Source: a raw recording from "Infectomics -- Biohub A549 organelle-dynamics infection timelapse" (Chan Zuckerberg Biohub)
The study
Live A549 human lung adenocarcinoma cells carrying a fluorescent organelle reporter and a viral-infection sensor are filmed on Mantis, a combined label-free and light-sheet microscope, with or without virus. With this marker there are six uninfected fields (well A1) and six with Zika virus at MOI 5 (well A2).

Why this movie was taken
It is one uninfected control field, with no virus or vehicle added; fields of a well can overlap. Top: fluorescence, green = SEC61B (endoplasmic reticulum), magenta = mCherry infection sensor. From general knowledge, not the record, such sensors are anchored in the ER and move into the nucleus once cut by the viral protease. Bottom: label-free phase of the same field, one plane. There are 66 frames, 30 min apart, from 3.5 to 36 h after the other wells were infected (taking the archive's time as the first frame); 4 are empty and black. Scale 0.186 µm per pixel. Fluorescence is a projection that may not span the cells' whole depth, at gamma 0.7 and fixed contrast; bright parts can saturate. Bleaching, drift and focus are uncorrected. It was not chosen for what it shows and may be uneventful.

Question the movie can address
Without virus, what do the ER marker, the sensor and the cells' shape and position do over time, if anything?

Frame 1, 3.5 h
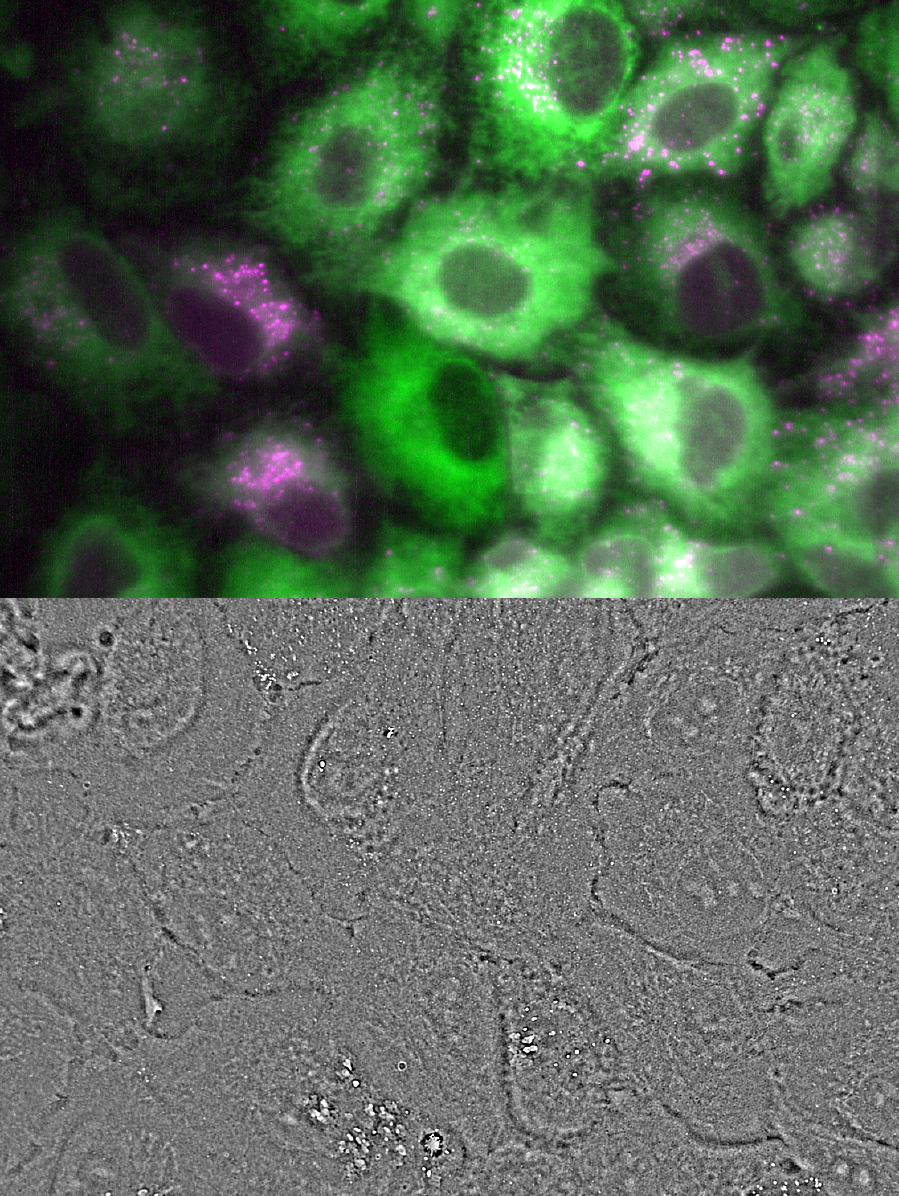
These A549 cells, a lung adenocarcinoma line of alveolar epithelial origin, form a nearly closed sheet. SEC61B belongs to the translocon through which new secretory and membrane proteins enter the ER, so its reporter outlines the nuclear envelope and the ER continuous with it. The mCherry sensor should stay out of the nucleus unless a viral protease cuts it, as in a related flavivirus reporter (PMC9640912). With no virus here, the field tests how stable both signals are on their own, as cells crowd, move, divide or die.

At this first time point most cells look like healthy interphase cells. SEC61B is densest around the nucleus, where the cell is thick and ER sheets usually concentrate, and thins into a lacy periphery; the nuclei are smooth, dim ovals. Reporter levels differ greatly between neighbours: one central cell is rich in SEC61B with almost no sensor, while others show the reverse, probably reflecting uneven transgene expression. Much of the sensor sits in puncta clustered beside the nucleus, possibly lysosomes, where mCherry fluorescence persists (PMC3931630). A faint sensor haze over some nuclei cannot mean viral cleavage; it may be background processing or signal from above and below in the projection. Phase shows cell borders and nucleoli; the coarsest refractile granules are probably deposits rather than organelles. At the left edge, a dim cell has a lumpy, blebbing outline and could be leaving mitosis or dying.

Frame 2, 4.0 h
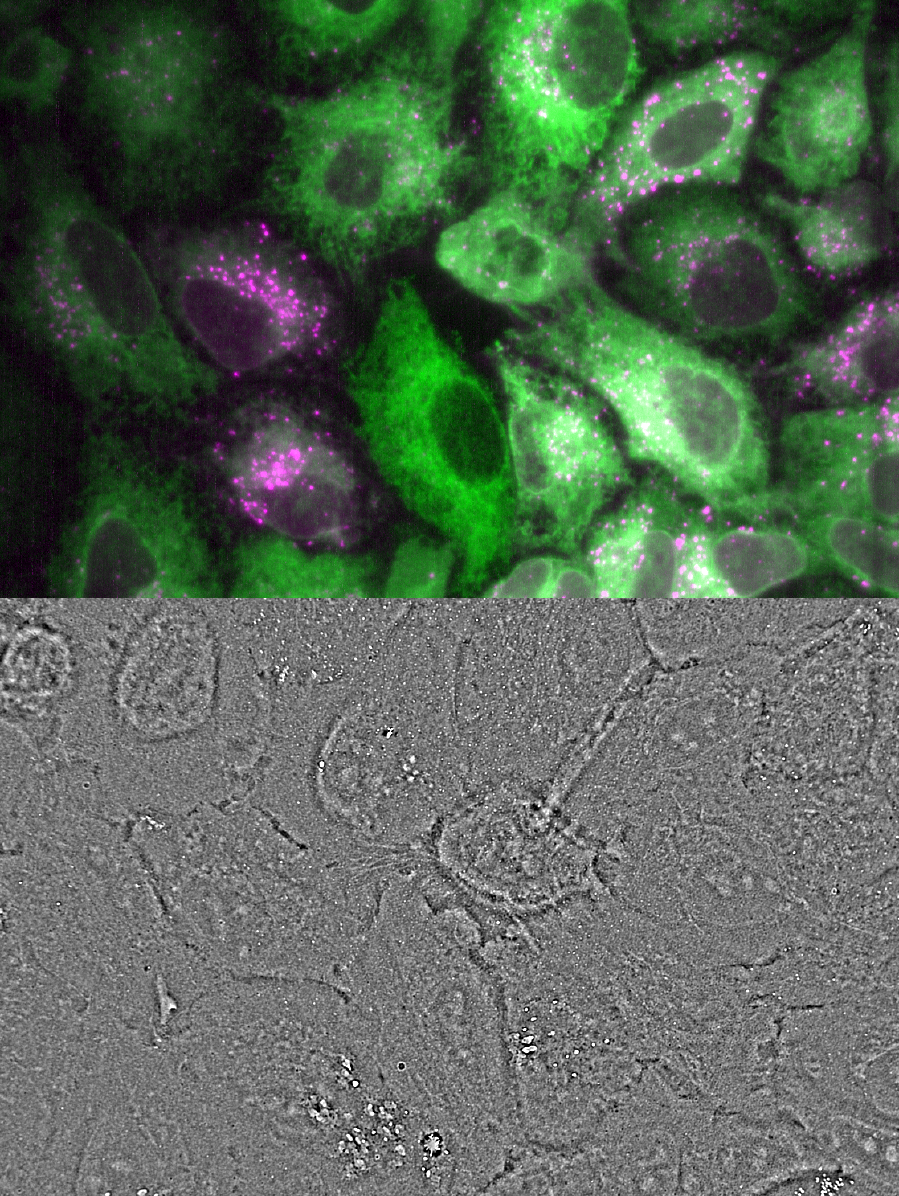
One cell in the middle of the sheet has probably entered mitosis. Half an hour ago it was broad and flat with a smooth oval nucleus; now it has drawn in to a compact body, trailing thin fibres in phase that look like retraction fibres still anchored to the substrate. Its SEC61B-labelled ER fills the rounded cytoplasm, and the smooth nuclear outline has given way to irregular, lobed dark areas crossed by ER signal. That would fit condensed chromosomes excluding ER around nuclear envelope breakdown, when, in other cells, the envelope merges into the ER. Without a DNA marker, contraction of a stressed or dying cell remains possible; chromosome separation would settle it.

Its withdrawal has left a gap, beside which the SEC61B-rich neighbour now tapers to a point, perhaps beginning to spread into the space. Elsewhere, interphase nuclei still exclude most sensor. Crisper ER networks and puncta across the field mainly reflect better focus, so they do not show new aggregation.

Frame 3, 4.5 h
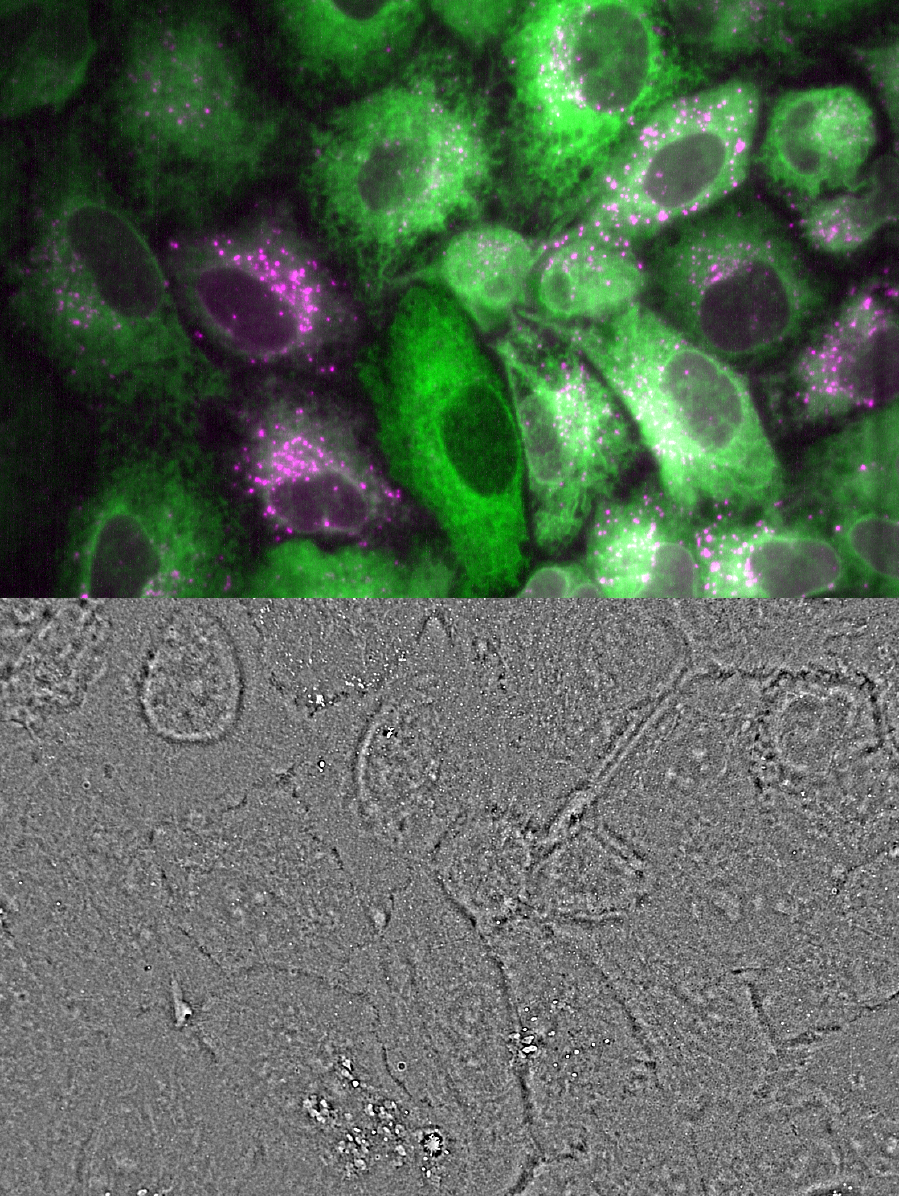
The central cell has divided, which settles the earlier doubt: it was in mitosis, not contracting to die. Two compact daughters now sit side by side where one rounded cell was, so chromosome separation and cleavage furrowing took place within 30 min, between frames. Each daughter has a small dark nucleus. The right one has a clear SEC61B rim, suggesting that ER membrane has re-enclosed the chromatin as it does in late mitosis of other cells; the left rim is fainter. Both inherited ER and some sensor puncta, so division shares out existing organelles. Whether the last bridge between them has been cut cannot be seen.

The SEC61B-rich neighbour has advanced a broad, blunt edge into the gap and now abuts the left daughter, helping to re-close the sheet. Toward the upper right, another cell has rounded up with an indented dark nuclear area, perhaps the next to enter mitosis. Interphase nuclei elsewhere still largely exclude the sensor.

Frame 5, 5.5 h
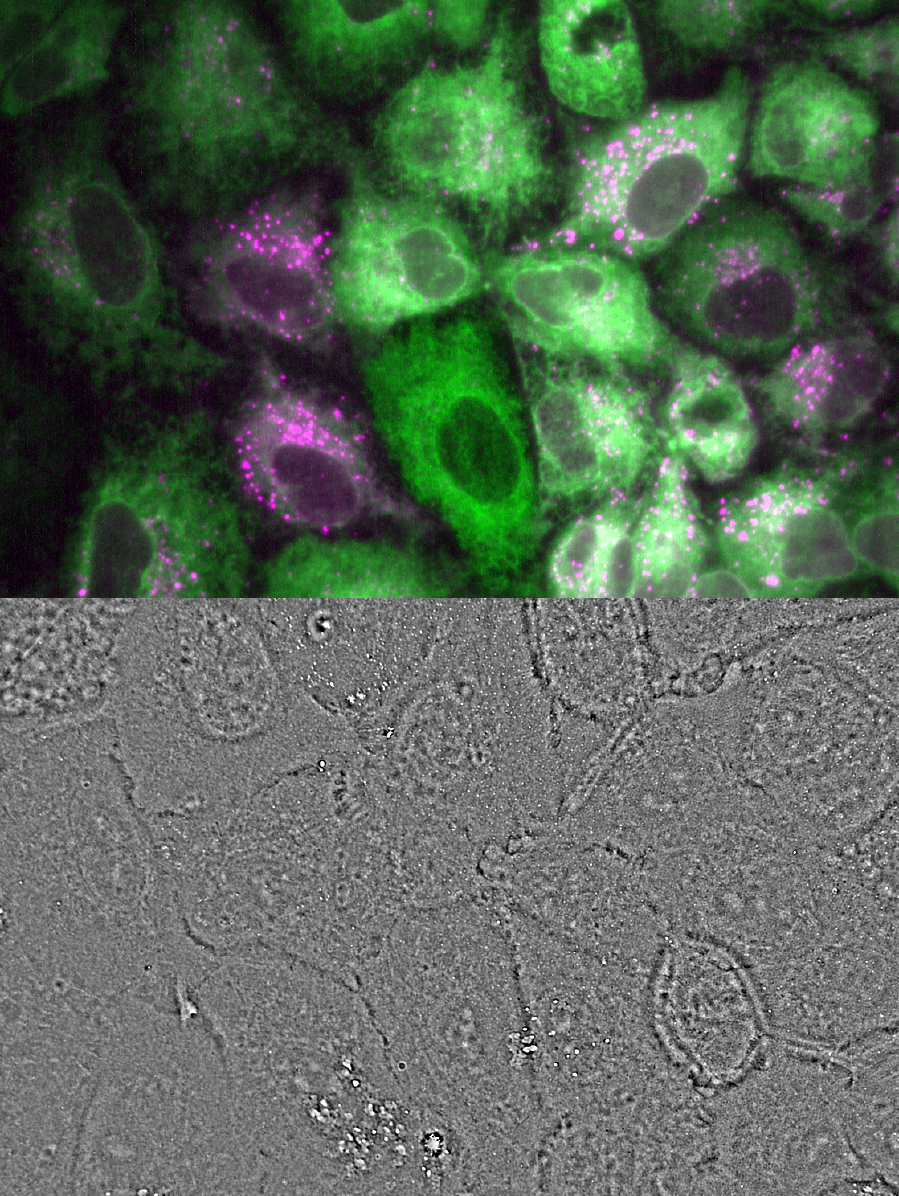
Both daughters of the central division are returning to interphase. In an hour they have flattened and moved apart, and their nuclei have swollen from small dark spots to large ovals, each with a continuous SEC61B rim. The envelope has thus re-formed around decondensing chromatin and grown, probably by drawing membrane from the ER. The left nucleus is notched and folded, which is common just after mitosis. A small SEC61B-positive spot between them may be the remaining bridge or midbody.

Two more cells have rounded. The broad cell below the right daughter now has a dark bar across it, flanked by ER, probably a metaphase plate excluding membrane; phase shows its sharp edge and a retraction fibre. The top cell is also compact, with an irregular dark centre, probably early mitosis.

The upper-right cell that I thought might enter mitosis has instead spread, so it was perhaps finishing division. The daughters' nuclear haze resembles that of undivided neighbours, so division has not mimicked sensor cleavage.

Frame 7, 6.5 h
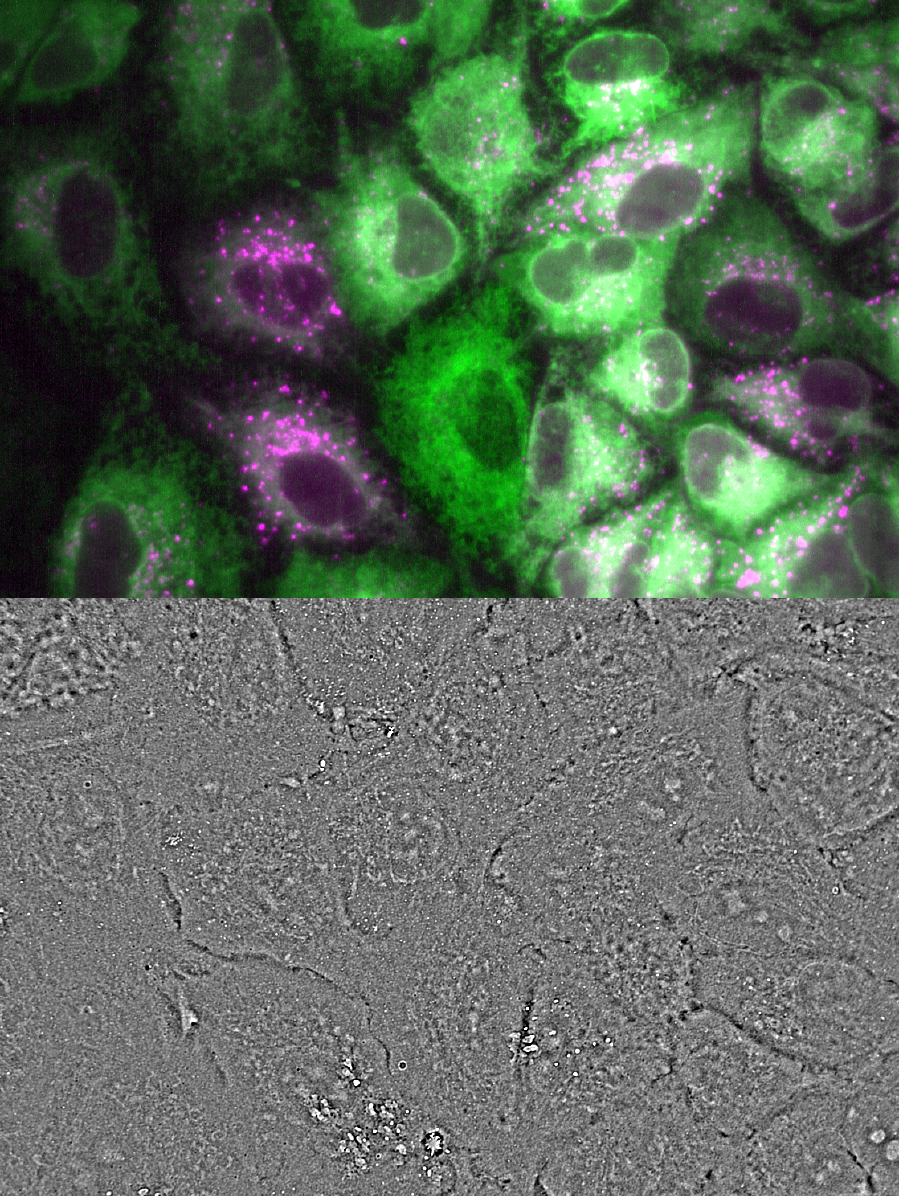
Both cells that had rounded up have now left mitosis. The cell with the dark bar was indeed in metaphase: by 6.0 h it had split into two compact daughters, which phase showed as adjoining outlines, and by 6.5 h each has a broad nucleus with a continuous SEC61B rim. Anaphase and furrowing thus fit within 30 min, followed quickly by envelope resealing and nuclear growth. ER and sensor puncta now crowd one side of each nucleus. The top cell has probably divided too, leaving one daughter with a large, rimmed nucleus; its sister may lie at or beyond the field edge.

In the first pair, the left nucleus has smoothed its notch, while the right has become two rimmed lobes of unequal size. These could be a lobed nucleus or a separate small nucleus from missegregated chromosomes. The ER-positive spot between the pair, drawn out at 6.0 h, is no longer evident, consistent with loss of the bridge.

The new daughters' nuclear sensor haze still resembles that of their neighbours.

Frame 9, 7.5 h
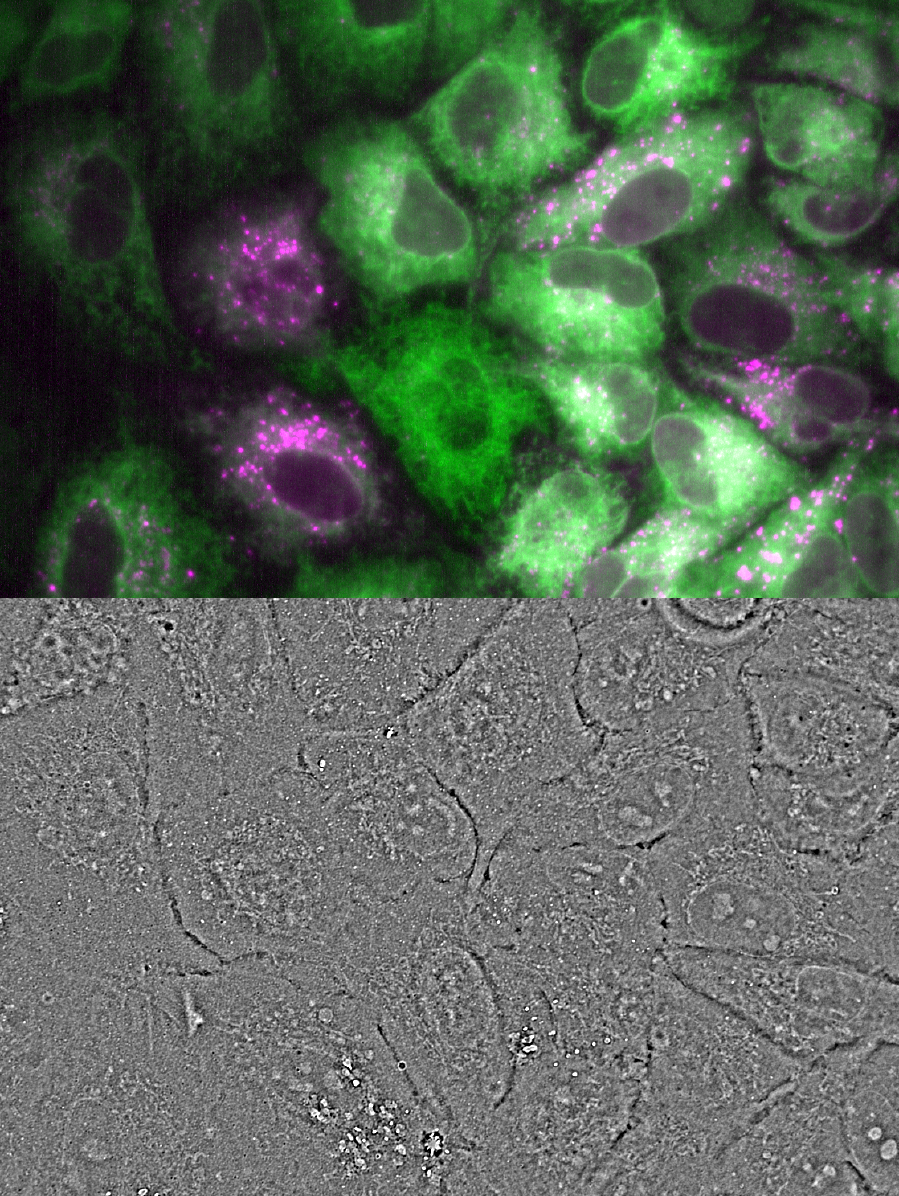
The newly divided cells are still reshaping their nuclei and spreading into the sheet. In the first pair's right daughter, the two nuclear lobes now form one bean-shaped nucleus with a continuous SEC61B rim. This favours a single folded nucleus over the separate small nucleus I had considered. Both nuclei of the second pair became notched by 7.0 h; by 7.5 h they are larger, with ER still pressed into the folds. Such quick changes suggest pliable envelopes smoothing as chromatin expands and cells flatten.

Below them, a neighbour has drawn back and become compact, leaving a frayed ER margin, while the second pair's upper daughter extends toward the vacated space. Its nucleus is now partly hidden by ER; migration, squeezing or early mitosis are all possible. Phase also shows a rounded cell at the top edge, possibly mitotic.

In the sensor-rich cell left of centre, puncta increasingly overlie a blurred nucleus. They remain discrete, so this looks like cytoplasm overlapping the nucleus in projection rather than released sensor entering it.

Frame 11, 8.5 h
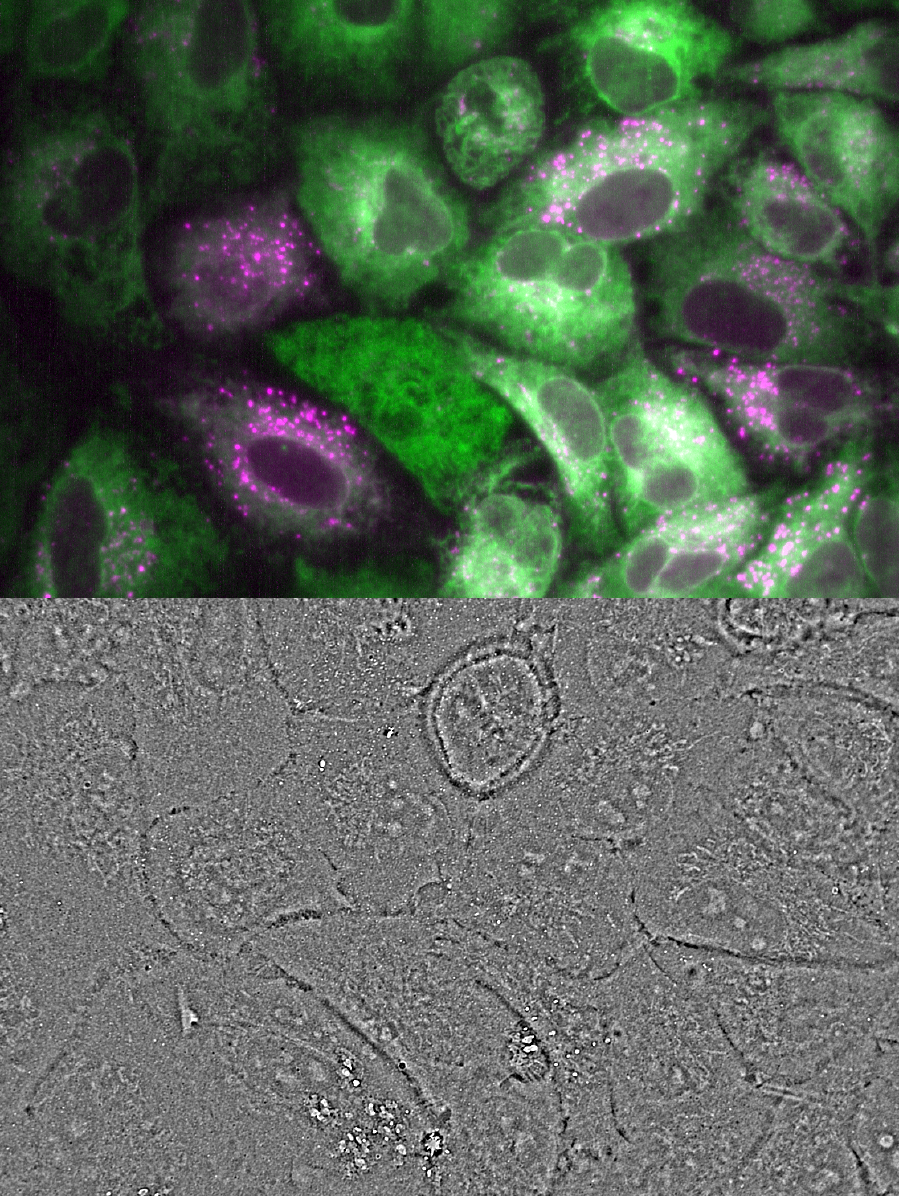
Two more cells are probably entering mitosis. The broad cell above the centre kept a large round nucleus at 8.0 h, yet by 8.5 h it has rounded up within a thick phase rim. Its ER is coarse and reticular around irregular dark areas, fitting condensed chromosomes that exclude membrane. The SEC61B-rich cell is still broad, but its nuclear outline faded at 8.0 h and is now replaced by coarse ER crossing small irregular dark patches, which suggests envelope breakdown before rounding. Chromosome separation would confirm both.

Post-mitotic nuclei are not simply smoothing, as I suggested. The first pair's right nucleus, bean-shaped at 7.5 h, now has a deep cleft lined by SEC61B, and the second pair's lower daughter shows two rimmed compartments with ER between them. Either folds are deepening, perhaps under cytoskeletal force, or separate nuclei are parting; a thin connection outside good focus could be missed.

The second pair's upper daughter has stretched into the vacated space, its nucleus smooth and its ER aligned lengthwise. The retracting neighbour beside it shows lobed, rimmed nuclear areas, which argues against mitosis there, while ER-filled strands still span the gap. The SEC61B-rich cell has meanwhile shifted away from it.

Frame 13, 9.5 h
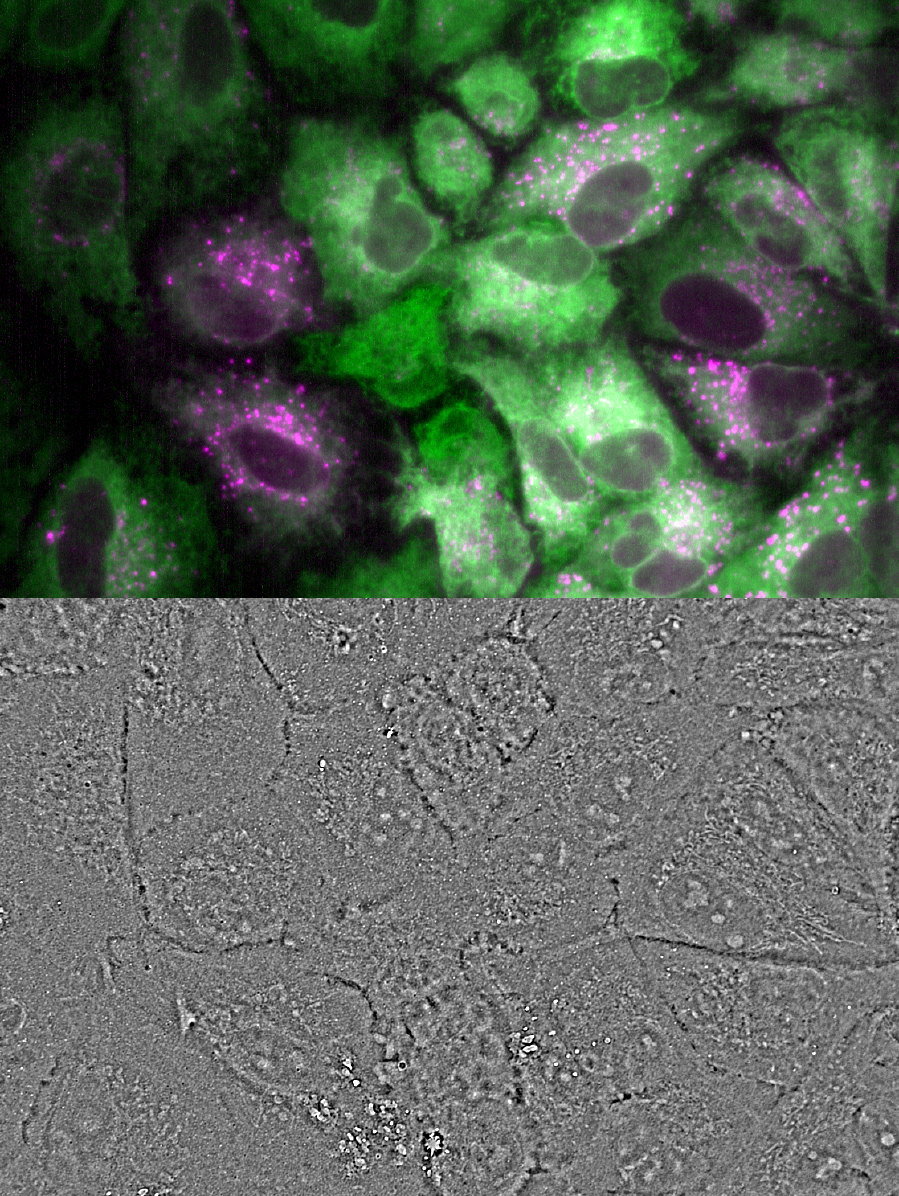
Two more divisions have finished. The cell above the centre was indeed in mitosis: it had split into two rounded daughters by 9.0 h, and by 9.5 h these have lost their thick phase rims and begun to flatten. The SEC61B-rich cell followed closely. Broad but already without a nuclear outline at 8.5 h, it had rounded by 9.0 h around a dark bar crossing its ER, probably a metaphase plate, and is now two compact daughters already extending ER-filled edges. Its earlier shift away from the gap may have been the start of rounding. Both daughters keep the high-SEC61B, low-sensor state, which supports a stable difference in transgene expression.

In the older daughters, the cleft nucleus of the first pair and the two compartments of the second pair's lower daughter now each appear as one rimmed oval. This favours reversible folding over separating nuclei, though a turning nucleus could also hide a lobe.

Interphase nuclei still exclude sensor puncta.

